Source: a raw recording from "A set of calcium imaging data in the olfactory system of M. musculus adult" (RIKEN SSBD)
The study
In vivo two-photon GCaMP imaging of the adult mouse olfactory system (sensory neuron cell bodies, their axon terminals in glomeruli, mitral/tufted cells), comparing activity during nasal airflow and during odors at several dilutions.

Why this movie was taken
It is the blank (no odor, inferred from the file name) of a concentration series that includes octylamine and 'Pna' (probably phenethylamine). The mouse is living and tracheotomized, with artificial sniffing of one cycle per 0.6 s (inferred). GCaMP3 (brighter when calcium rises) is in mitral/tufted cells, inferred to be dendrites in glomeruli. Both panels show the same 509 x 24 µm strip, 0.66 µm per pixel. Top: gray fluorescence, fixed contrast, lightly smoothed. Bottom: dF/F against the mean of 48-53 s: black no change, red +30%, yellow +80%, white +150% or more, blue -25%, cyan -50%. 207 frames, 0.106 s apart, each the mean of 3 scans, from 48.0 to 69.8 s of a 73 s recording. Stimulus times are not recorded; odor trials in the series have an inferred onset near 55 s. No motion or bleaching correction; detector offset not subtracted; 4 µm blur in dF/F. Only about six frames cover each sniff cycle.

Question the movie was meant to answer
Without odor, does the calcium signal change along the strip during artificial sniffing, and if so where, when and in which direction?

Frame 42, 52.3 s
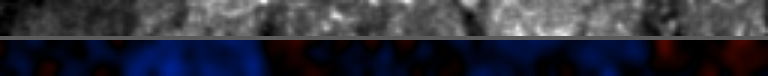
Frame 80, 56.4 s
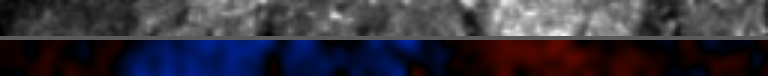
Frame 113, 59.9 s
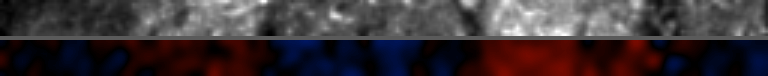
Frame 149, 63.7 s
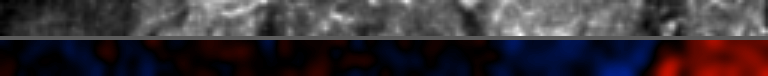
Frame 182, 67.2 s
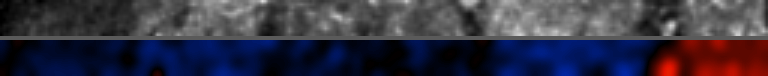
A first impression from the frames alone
Odor-free stepwise changes at about 55.3 and 62 s, with different glomeruli affected at each. Seen: the bright glomerulus and dim end jump near 55.3-55.4 s while the patch beside the first gap is low. The patch and middle jump near 62.0 s. Earlier notes place odor onset and offset in other trials of this strip at about these times. Inference: the blank valve itself may change airflow, pressure or trace odor and engage specific glomeruli. If so, part of an odor response in this series is a flow response. Against a simple on/off stimulus, the bright glomerulus peaks near 59.1 s and has lost its elevation by about 61.7 s. This is one trial with inferred valve times, so coincidence remains possible.

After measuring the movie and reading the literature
Odor-free trial shows changes at odor switch times
In one odor-free trial, some smell-map units in a mouse brain changed activity close to the times when odor started and stopped in other trials, and one unit rose at the stop in all five trials seen, but chance timing in this single blank cannot be excluded.

First what is missing: there is one blank, no valve or flow record, and the first 48 s of the recording are not in the movie. Whether switching caused these changes therefore cannot be tested here.

The changes themselves are real. With the 0.6 s sniff wave averaged out, the dim end and bright glomerulus rise and the patch beside the first gap dips in the sniff centred at 55.5 s; the patch and middle glomerulus rise at 62.1 s. The strip does not move, frames are not repeated, and neighbours change in opposite directions. The bright glomerulus peaks at 59.1 s and has mostly fallen back by 61.5 s.

Odor trials date the switches. The far-right glomerulus begins responding at 55.0-55.2 s in four of four, and begins to fall at 61.0-61.1 s in the three Pna trials; with octylamine it first rises and falls about a second later. In the blank, the largest step of five of five glomeruli lies near those times. Surrogates reach this rarely (p=0.00025), with windows partly chosen after looking, but sliding the schedule does as well at 5-9% of positions and circular shifts at 3-5%. The offset alone is unusual (p=0.009); the onset is not (p=0.14). Steps as large as the onset's occur at 56.7 and 64.6 s, and the dim end has equal bumps at 58.5 and 60.9 s. The first reader's refuting criterion is largely met for the onset.

The best support is the middle glomerulus: its largest rise falls in the 61.8-62.1 s sniff in five of five movies. The 1:2700 trial shares the blank's sniff timing by chance and the rises match sniff by sniff. Against this, the blank's middle glomerulus has an almost equal step at 57.7 s (7.8 against 8.3%), and in three odor trials the rise starts up to a second earlier and is larger, so rebound after odor may explain those.

Test odor leaking into the blank is unlikely at onset: the far-right glomerulus, at +250-340% with 1:2700, stays within 3% from 55 to 61 s. Solvent is not excluded, and that glomerulus's rise after 62.5 s is unexplained.

I give a switch-linked event about 0.45 and coincident spontaneous fluctuation about 0.45. A mechanical cause is untested; sniff period and phase do not change. Nothing here shows that the large odor responses are flow responses.

Airflow-driven mitral/tufted activity is established; the nearest paper opened, PMC6597857, reports clean-air responses and post-odor transients. What might be new is one glomerulus rising at switch-back in a blank as well. The likely source paper could not be read.

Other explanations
1. Spontaneous or state-dependent fluctuation coinciding with the schedule (about 0.45). For: all the off-schedule steps above; shift tests of only 3-9%; the first 48 s of the recording are not in the movie, so the spontaneous rate is poorly known. Against: A, B and C are quieter before 54.5 s (detrended SD 0.026, 0.018, 0.010 versus 0.073, 0.042, 0.031 at 55-61 s), though E is not (0.017 versus 0.018) and D only slightly (0.026 versus 0.037); 5 of 5 largest steps near schedule.
2. Trace odor or solvent in the blank line (about 0.1 within the timed link). For: glomerulus-specific signs; late E rise. Against: E silent at 55-61 s, which argues against the test amines; solvent not excluded.
3. C's rise in odor trials is post-odor rebound or release from inhibition, unrelated to the blank rise. For: C was below baseline in Pna100 and Pna300, and the odor-trial steps in Oca100, Pna100 and Pna300 are larger (18-26% versus 8%). Against: C was above baseline before its rise in Oca100 and Pna2700. Not excluded, and it would remove the 5-of-5 argument.
4. Motion, focus, gain, splicing, display (below 0.03): checks.

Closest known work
Nearest: PMC6597857 (opened): mouse artificial inhalation with GCaMP; clean-air excitation or suppression in a minority of mitral/tufted cells, baseline fluctuating over a trial, small post-odor transients blamed on residual odor. Same: odor-free responses of both signs, transients after odor. Left as possibly new: a rise at the switch-back time in one glomerulus, also in a blank.
PMC3027679 (opened): rat, deodorized flow alone gives respiration-tuned mitral/tufted activity. Differs: electrodes, no switch-time steps, no glomeruli.
PMC3578271 (opened): OFF responses of juxtaglomerular cells to real odor; no spontaneous transients in glomerular neuropil except with deep breaths. Differs: interneurons, no blank steps seen in the passages read.
PMC13116878 (opened): glomerular basal activity depends on nasal airflow; cites airflow responses in about 50% of OSN and 80% of mitral glomeruli. Differs: steady maps.
PMC12506969 (opened): airflow discrimination, interneuron calcium. Differs: deliberate flow steps.
PMC3626767 (opened): olfactometer swaps clean for odor flow; no blank result seen.

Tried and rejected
Motion/focus, saturation and repeated frames: rejected. Changed sniff period or phase: not seen. C step map against odor-trial mean: r=0.56, but 12% of other times match as well, so not diagnostic. Whole-strip map match with odor trials at 62 s: 0.22 with octylamine, -0.17 to -0.27 with Pna; at 55.3 s 0.40 and -0.22 to -0.29, so no common pattern. Test odor at onset: unlikely, silent E. Positive control: pair statistic p=0.00025 in 4 of 4 odor movies. dF/F circular shift and phase surrogates of a check: discarded as invalid. Guessed paper ids were wrong or unavailable.
PROCESSING: three scans are averaged per frame and about 5.7 frames cover a sniff; a six-frame mean leaves roughly 5% of the sniff wave, about 0.5% (inference), below the steps. A fixed 48-53 s baseline cannot create later steps, but the excerpt hides the earlier 48 s that would give the null.

